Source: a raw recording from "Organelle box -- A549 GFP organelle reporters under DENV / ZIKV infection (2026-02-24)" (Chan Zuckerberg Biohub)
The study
Live human A549 lung adenocarcinoma cells, each well carrying one GFP-tagged organelle marker, are imaged in 3D every 6 h on a spinning-disk confocal, in two uninfected wells, one dengue-virus well and one Zika-virus well per marker.

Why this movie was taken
It is one of 9 VPS35 fields from dengue well C3, part of a systematic collection and not chosen for what it shows. Left panel: GFP-tagged VPS35, a marker for retromer / endosomes. Right panel: label-free phase, one plane. Four frames, at 0, 6, 12 and 18 h after the first frame; 0.352 µm per pixel. Filming began a few hours after virus was added; the exact delay and dose are not given. No channel reports which cells are infected. GFP is a maximum projection that may not span the whole cell depth, shown with gamma 0.7 and fixed contrast; the brightest parts can saturate. Bleaching, drift and focus are uncorrected. Cells can move, divide or detach unseen between frames. Fields of one well may overlap and are not independent replicates.

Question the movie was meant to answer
Do the distribution and brightness of GFP-VPS35, and the cells' appearance in phase, change over 18 h in a dengue-exposed well, and does any change differ from that in uninfected and Zika wells?

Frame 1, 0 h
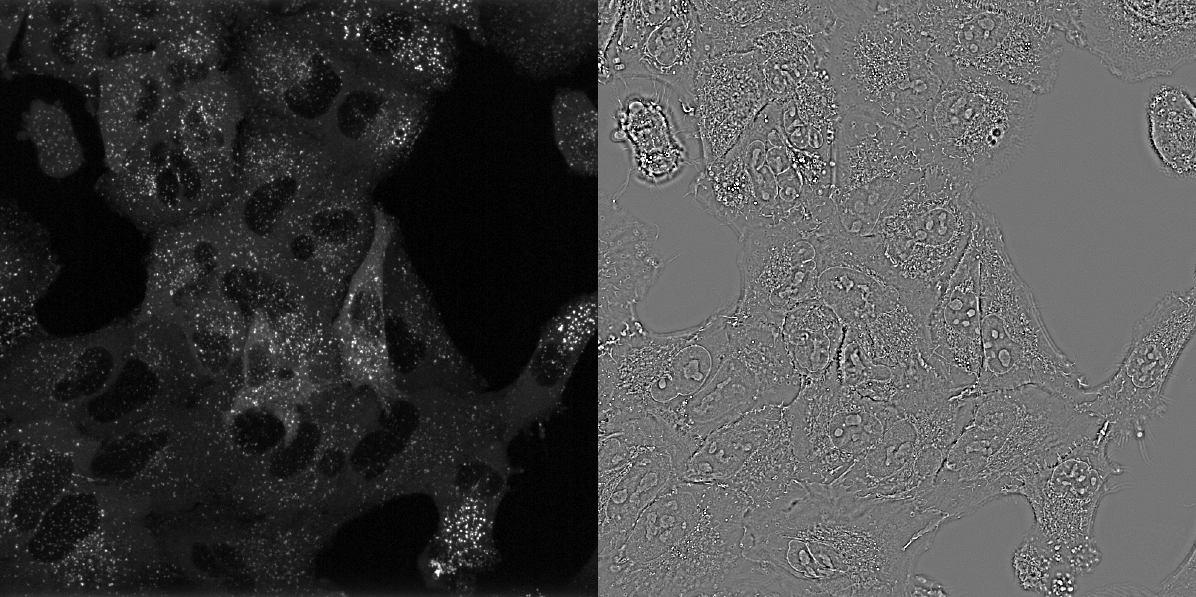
These A549 epithelial cells sort endosomal cargo with retromer, whose VPS35 subunit forms a trimer with VPS26 and VPS29. In other cells, Rab7 and SNX3 help recruit the trimer from the cytosol to endosomes (PMC6031384), where it diverts receptors and transporters from lysosomal degradation to the Golgi or plasma membrane. Dengue virus enters through endosomes and, after acid-triggered fusion, replicates on ER membranes. The experiment asks whether endosomal sorting changes as infection proceeds, though no signal here identifies infected cells.

Now most cells hold VPS35 in both expected pools: many small puncta, probably endosomes, on a dim cytosolic haze that is largely excluded from nuclei. Most are flat and joined in a patchy sheet, with nuclei and nucleoli clear in phase, so there is no widespread cytopathic damage. The cells already differ, however. Two cells, a spindle and a neighbour arched around an adjacent nucleus, have a cytosolic haze two to three times that of the sheet, perhaps from higher expression or greater thickness. Two cells at the free edge carry larger puncta, about three times brighter than the sheet's, crowded to one side of the nucleus. One of these borders rounded, bleb-like bodies. Two compact, rounded cells may be dividing, loosely attached or dying; in the isolated one the haze shows no nuclear shadow, which would fit mitosis but could also be cytosol projected over a nucleus. With virus added hours earlier, this is not a pre-infection baseline, and such variation could equally reflect expression, crowding or stress.

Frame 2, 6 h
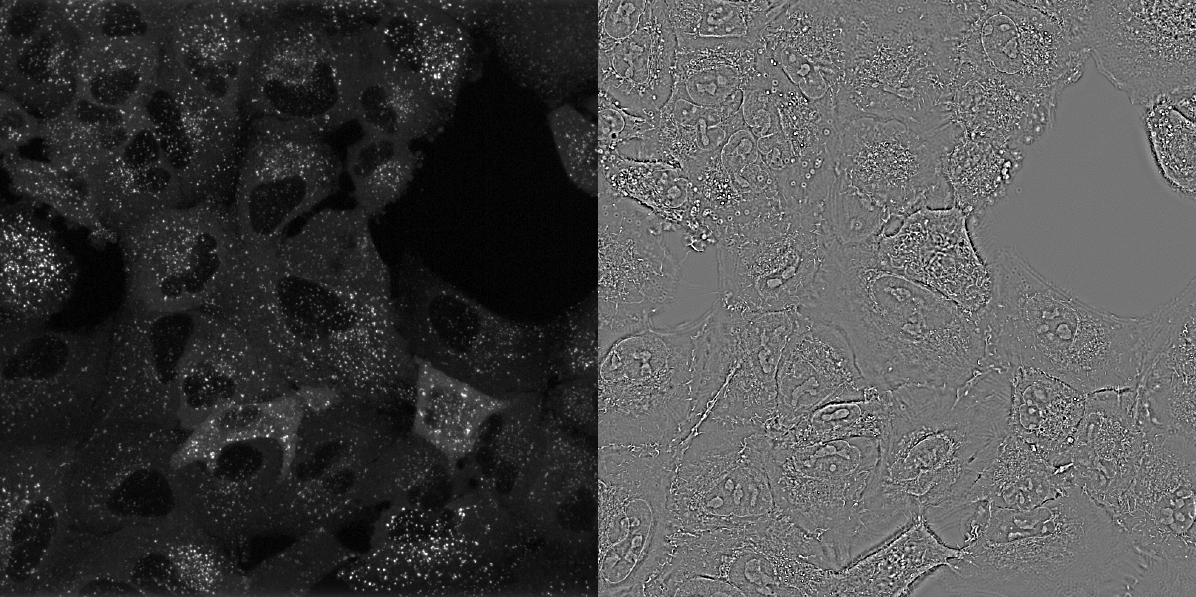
The A549 sheet is still motile and spreading: over 6 h its cells have changed neighbours, closed about three quarters of the left gap and a quarter of the right one, and filled nearly all the open space along the lower edge. Crawling and spreading probably account for most of this, perhaps with division, although stage drift may add to the displacement. Too much moved between frames to follow most cells individually.

Retromer remains on endosomes, as VPS35 still forms dispersed puncta over a weak cytosolic haze, with no general loss or collapse toward nuclei. A few cells again hold larger, brighter puncta. Two cells with strong haze, one angular and one arched over a neighbour's nucleus, are probably the pair seen at 0 h: their haze is nearly unchanged although the spindle would have become compact. One thick-looking, compact cell in phase has only modest haze. Together these make shape or thickness alone a weaker explanation and differing expression more plausible.

The isolated rounded cell is no longer recognisable; it may have respread, moved, divided or detached. Small rounded bodies along both gap edges carry weak VPS35 haze, so at least some are probably cytoplasmic blebs or cell fragments, but most cells remain flat. Dengue could be replicating on ER without visibly altering retromer; nothing here tests that.

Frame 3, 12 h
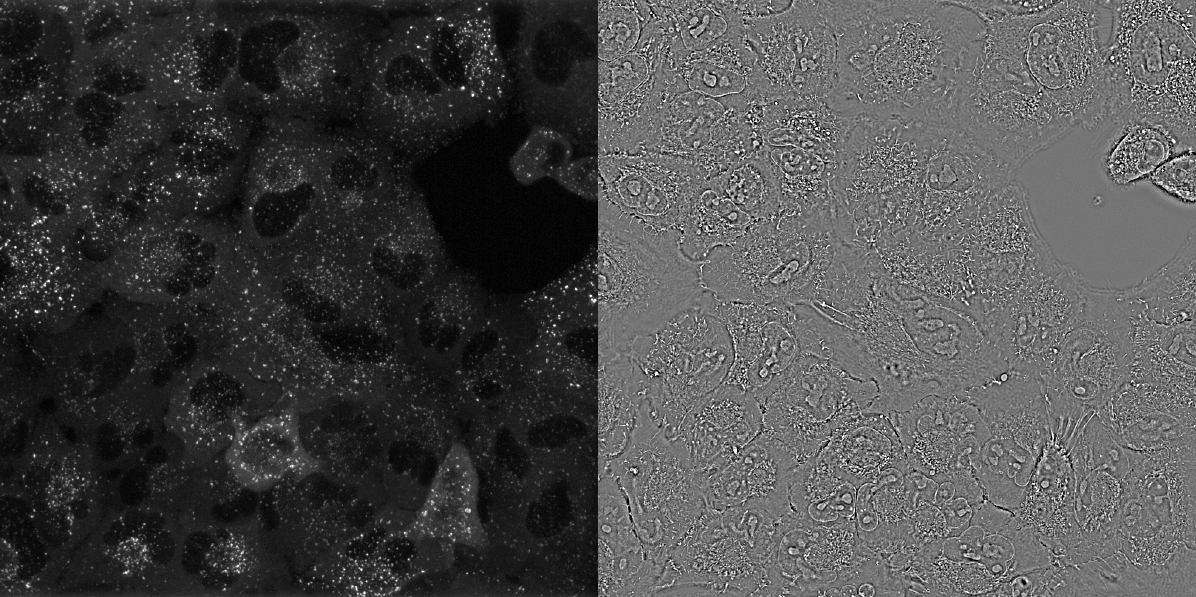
The A549 sheet keeps closing its gaps: the left opening is now filled, and a smooth, thin margin of spread cells has cut the remaining one by nearly half in 6 h. Continued crawling and spreading explain this, probably with some division, and many exposed cells evidently remain adherent and motile. The bleb-like bodies along the earlier edges are largely gone, so they did not herald widespread death.

Retromer still sits on dispersed or juxtanuclear endosomes in most cells, and neither the brightness nor the density of its bright puncta has changed appreciably since 6 h. Two strong-haze cells, probably the same pair as at 6 h, have changed shape yet kept their haze within about 6%, favouring a stable expression difference over a passing shape effect. One is now triangular, with fine fibres at one end suggesting partial retraction.

Two thick, rounded cells sit at the gap. The more exposed one has a single nucleus with a clear outline that excludes VPS35, so it is not in mitosis now, though the two could be recent daughters, poorly attached or stressed. Clustered nuclear profiles low in the sheet may be lobed or multiple nuclei, or overlapping cells; neither identifies infection.

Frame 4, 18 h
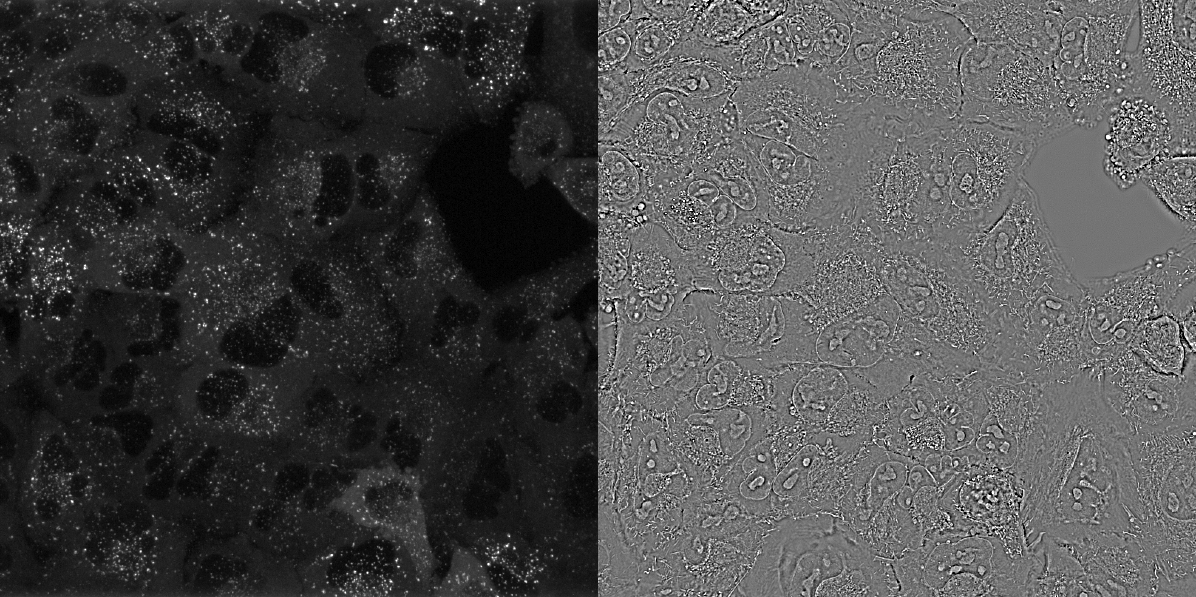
Gap closure has slowed: the A549 sheet reduced the remaining opening by only about a fifth over these 6 h, and its edge now runs in taut stretches between pointed cell corners, suggesting tension between anchored cells. Inside the sheet, cells still rearrange and mostly remain flat.

One of the two rounded cells beside the gap has become coarsely granular and knobbly, with small round bodies nearby. Its surface knobs contain VPS35 haze, so they are probably blebs; its bright puncta are fewer, but it has lost only about 15% of its haze and still excludes VPS35 from a nucleus. It has therefore probably not lysed and is unlikely to be in mitosis. Early death, infection, poor attachment or other stress could each cause such blebbing. Its neighbour remains rounded without the same granularity.

Retromer otherwise stays on dispersed or juxtanuclear puncta, although bright puncta have become about a fifth sparser across the sheet. Two strong-haze cells remain, one cut off by the lower field edge. The complete one is only about 10% dimmer than the brighter of the pair at 12 h, with coarse granules over its nucleus in phase; this still favours a lasting expression difference, if these are the same cells. Multiple or lobed nuclear profiles recur across the sheet, cause unknown. Thus this field shows no general retromer redistribution over 18 h. Similar puncta loss occurs in some uninfected fields, and cells with similar blebs appear in the uninfected and Zika wells, so neither can be attributed to dengue.

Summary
In these A549 cells, retromer cycles between cytosol and endosomes, where it rescues receptors and transporters from degradation (known from other work). Dengue enters through endosomes but replicates on ER, so any effect on VPS35 could be indirect.

At 0 h, VPS35 marked many puncta over a weak cytosolic haze in a patchy sheet of mostly flat cells. A few cells had larger, crowded puncta, and two had strong haze. By 6 h the cells had rearranged, narrowed both side gaps and filled most of the lower space; by 12 h they had closed the left opening and nearly halved the right one. Crawling and spreading, probably with some division, explain this, though drift may contribute. By 18 h closure of the last gap had slowed, and its edge was drawn into taut stretches.

Throughout, VPS35 stayed on dispersed or juxtanuclear puncta, with bright puncta becoming sparser mainly after 12 h. Between 12 and 18 h, one rounded cell at the gap became knobbly and granular but kept most of its VPS35 haze: blebbing, possibly early death. Most cells stayed flat and attached.

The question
VPS35 distribution did not change in any general way: all four frames show puncta over weak haze, and crowding of puncta stayed constant. Over 18 h puncta became about 20% sparser per covered area, and bright ones about 30% sparser. The same measure readily separates the 0 h bright-puncta cells from the sheet.

Compared with other fields from this dataset, these declines are not distinctive: bright puncta fell by about 38% in a second dengue field, 24% in one Zika field, and 33%, 35% and 0% in three uninfected fields. Bleaching, focus and spreading could all contribute. In phase, gaps filled in every well examined, and blebbing cells also occurred in uninfected and Zika wells. So these few fields show no dengue-specific change in VPS35, though small effects remain possible with one or two fields per well. Large clear vacuoles appeared in a few cells of the second dengue field at 18 h and in none of the three uninfected fields; one field cannot establish a cause.

Infected cells are unidentified and filming began after virus addition, so a response confined to few cells, or already complete, could be missed. Normal appearance does not exclude infection: in one study, A549 cultures that were all dengue-positive at 28 h looked like mock-infected ones (PMC3966871).

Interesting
1. Lobed or clustered nuclear profiles recur, conspicuously at 12 and 18 h, but some were present at 0 h and others occur in uninfected and Zika wells. They could reflect failed cytokinesis, abnormal nuclear shape or overlapping cells. I am confident of the profiles, not of multinucleation or of any difference between wells. DNA and membrane stains with frequent imaging, in all wells, would separate these.

2. Cells differ in VPS35 haze and in puncta size. Two strong-haze cells appear in every frame at two to three times the sheet's level despite changing shape, which favours a lasting excess of tagged VPS35 beyond what endosomes recruit, if they are the same pair; stress remains possible. Large puncta could be enlarged or clustered endosomes. VPS26, Rab7 and viral-antigen staining, with total VPS35 per cell, would test this.

3. A compact cell sits beside the right-hand gap in every frame, joined by a second at 12 h. If it is the same cell, prolonged poor spreading fits better than a single mitosis, and its nucleus was intact at 12 h; the pair could still be daughters. Identity is uncertain. Imaging every 10 minutes with caspase and viral-antigen markers would show whether division, detachment or death follows, and whether infection matters.

